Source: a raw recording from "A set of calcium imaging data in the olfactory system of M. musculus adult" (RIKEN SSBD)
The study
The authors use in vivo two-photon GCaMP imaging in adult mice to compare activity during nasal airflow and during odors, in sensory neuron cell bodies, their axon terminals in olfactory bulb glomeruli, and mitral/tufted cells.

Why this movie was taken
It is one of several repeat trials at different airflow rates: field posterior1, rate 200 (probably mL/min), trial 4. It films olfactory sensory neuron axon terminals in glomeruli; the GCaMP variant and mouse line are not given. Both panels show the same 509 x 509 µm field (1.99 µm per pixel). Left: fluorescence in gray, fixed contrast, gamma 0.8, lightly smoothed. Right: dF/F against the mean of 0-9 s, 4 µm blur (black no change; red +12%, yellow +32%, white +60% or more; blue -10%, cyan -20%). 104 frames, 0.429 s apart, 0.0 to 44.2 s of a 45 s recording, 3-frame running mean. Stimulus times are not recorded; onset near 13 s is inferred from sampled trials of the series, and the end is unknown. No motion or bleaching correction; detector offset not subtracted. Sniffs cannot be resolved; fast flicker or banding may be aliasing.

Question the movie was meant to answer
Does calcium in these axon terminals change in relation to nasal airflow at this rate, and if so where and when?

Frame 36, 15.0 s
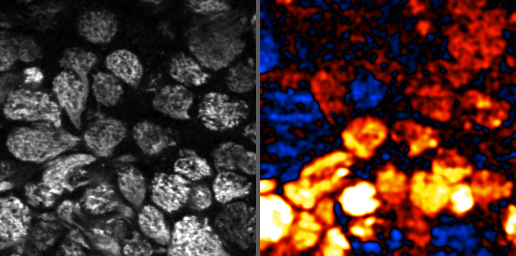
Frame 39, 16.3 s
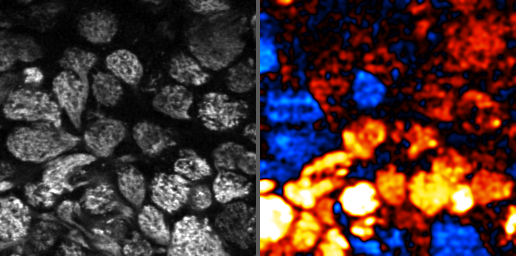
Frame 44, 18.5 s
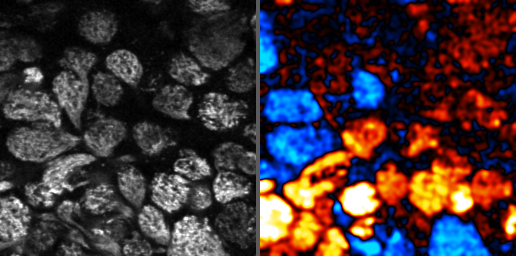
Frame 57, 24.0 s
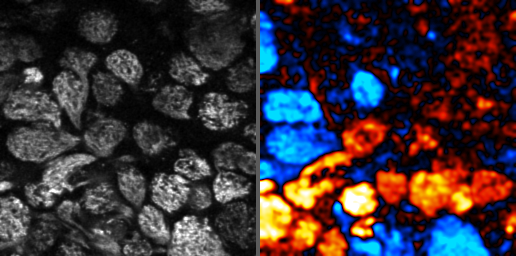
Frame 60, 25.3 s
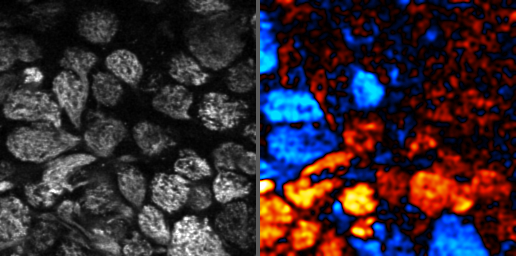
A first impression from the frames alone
A fixed set of sensory terminals loses calcium about a second after others are excited, with sharp glomerular borders and uneven recovery. Seen: no clear dips at 14.2 s. By 15.0 s several whole glomeruli are below baseline, and they deepen until about 24 s while neighbours such as the tapered and streaked glomeruli are level or raised. Recovery differs: the small glomerulus is mostly back by 31.8 s, but the left pair and the very bright one stay partly down. The summary reports the same dipping glomeruli in repeat trials. Inference: airflow may stop the spontaneous or breathing-driven firing of some receptor types, or active glomeruli may inhibit the terminals of inactive ones. In other work, presynaptic GABA-B inhibition stays mostly within a glomerulus, so suppression without prior excitation would be unusual if it is presynaptic. Different recovery rates suggest more than one process, perhaps lost firing plus drift.

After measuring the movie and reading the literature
Airflow quiets some smell inputs, excites others
When air flows through one mouse's nose, the same six of 39 patches of smell-receptor nerve endings lose calcium signal in all five medium and fast flow recordings, and in the single gentle-flow recording four of the six stay low after their visible neighbours' excitation has faded; the cause is untested.

The decisive tests cannot be run here: there is no zero-flow movie, no cell-body recording of these receptor types, no drug, and only one rate-50 trial was opened. The cause is therefore inferred.

The dips themselves are real. When air starts to flow, some glomeruli gain calcium, some do not change, and a third group falls below rest. Of 39 automatically outlined regions, 6 fall by more than 8% and 12 rise by more than 8% in all five movies at rates 200 and 300. Five of the six are the reader's named sites. In the main movie the named sites fall 19-35% in the gray panel, or 14-17% in the offset-retaining colour panel, against pre-stimulus noise of about 1-2%. Borders are about 12 µm wide, movement is at most 0.25 pixel, texture is kept and neighbours stay level. Averaging over three frames and the blur can shift timing slightly but cannot make such dips.

The one-second delay needs softening. Fitted onsets lag excitation by 0.3-1.3 s here and by almost nothing for several sites in 200_3. Slow calcium clearance would delay any fall, so timing does not show a synaptic relay.

The gentlest flow is the most informative. In the single rate-50 movie, excitation is brief: its median drops from +28% to zero by 20-24 s. The dip-set median is then -16%, and 4 of 6 regions are still at -15 to -26%, returning to about baseline by 27-30 s. Ongoing excitation of visible neighbours does not explain those four, and depth shows no relation to distance from excited regions. But the evidence is mixed. Two of six dips have faded by then; 6 of 21 non-responders and 2 of 12 excited regions also fall below -8% in that movie. Between the five faster-flow movies, dips deepen with excitation (rho -0.9), which both a common flow drive and lateral inhibition predict.

I favour reduced firing of some sensory neurons in the nose, at about 55%. Whether this is mechanical or reflects ambient or contaminant odor is open, and presynaptic inhibition remains possible. Recovery differs between sites: the small glomerulus is back by about 34 s while the others keep a third to a half of their dip at 39 s in this movie. Drift accounts for little of that.

The source paper was not accessible; the file name suggests that it plots this series, so its authors may show these dips. The nearest paper opened, PMC7335155, reports inhibitory OSN responses in glomeruli to odors at constant airflow. What is left as possibly new is suppression with airflow as the recorded stimulus that outlasts excitation at low flow: four regions, one movie, one field.

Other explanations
1. Excited glomeruli inhibit other terminals (GABA-B/D2), about 20%. For: dips begin up to 1.3 s after excitation and deepen with it across 200-300 movies (rho -0.9, n = 5), and 2 of 6 dips fade at rate 50. Against: 4 of 6 persist at rate 50 after visible excitation ends; no relation to distance; GABA-B reduction described as largely intraglomerular (PMC7335155). Long-lasting inhibition or excited glomeruli outside the field are not excluded.
2. Odor cause: flow washes out an ambient agonist, or carries an inhibitory odorant, about 20%. For: receptor-type specificity, and odor inhibition of OSNs is published. Nothing here tests it.
3. Movement, focus, bleaching or blood absorption, under 5%. Against: at most 0.25 px drift, texture kept, sharp borders, neighbours level or raised, recovery, repeats. Blood signal was not tested directly.
4. Drift as the cause of incomplete recovery: at most a minor part. Level sites are about -1 to -3% late in 200_4, dips -8 to -11%. In 200_1 most sites return to within a few percent, so the residue is not constant between trials.

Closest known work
Nearest opened: PMC7335155 (passages). Anesthetized, freely breathing OMP-GCaMP3 mice, glomeruli and OSN cell bodies. Same: inhibitory responses exist in OSNs and are 'more easily detected in glomeruli'; GABA-B reduction argued to be largely intraglomerular. Differs: odors in a constant 100 mL/min airflow, so airflow was not the variable. It cites Inagaki et al. 2020 (widespread OSN inhibition in vivo), not accessible. Left as new: dips with airflow as the only recorded stimulus, and their outlasting of excitation at low flow (4 of 6 regions, one movie).
PMC7378796 (passages): OSN terminals lock to sniffing without odor; cites Iwata 2017. No sustained airflow-induced suppression in the passages read.
PMC3027679 (passages): rat bulb, imposed nasal airflow; deodorized flow changes mitral/tufted patterns, including suppressive ones. Output cells, not terminals.
PMC5676773 (abstract only): inhibitory odors cut tonic firing of Drosophila sensory neurons; similar logic, other species and stimulus.
PMC4585128 and PMC9352350: opened; no matching suppression in the passages returned.

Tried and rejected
Lateral movement and duplicated frames; focus change, by texture; general bleaching, by level sites and pre-stimulus windows.
Projection, averaging and excerpting: single-plane full movies, no projection or excerpt. The 3-frame running mean and 4 µm blur can smear onset by about one frame and borders by a few µm, but cannot create whole-glomerulus dips lasting 10 s. The 0-9 s baseline and display black level affect depth, not the presence of dips; dips also appear with a 0-12 s baseline. Display gamma was inverted, so absolute percentages are approximate.
Withdrawn: 'near-saturated at low flow'; also any claim that dips are independent of excitation, since depth grows with it across 200-300 movies. The small site goes against a simple flow dose: it is shallowest in 300_2 (-18%) though deep at 50 (-26%).
A vessel ROI was too dark to control for blood signal. Some output of checks was cut off; missing 300-rate values are in a check. Only passages, not whole papers, were read.

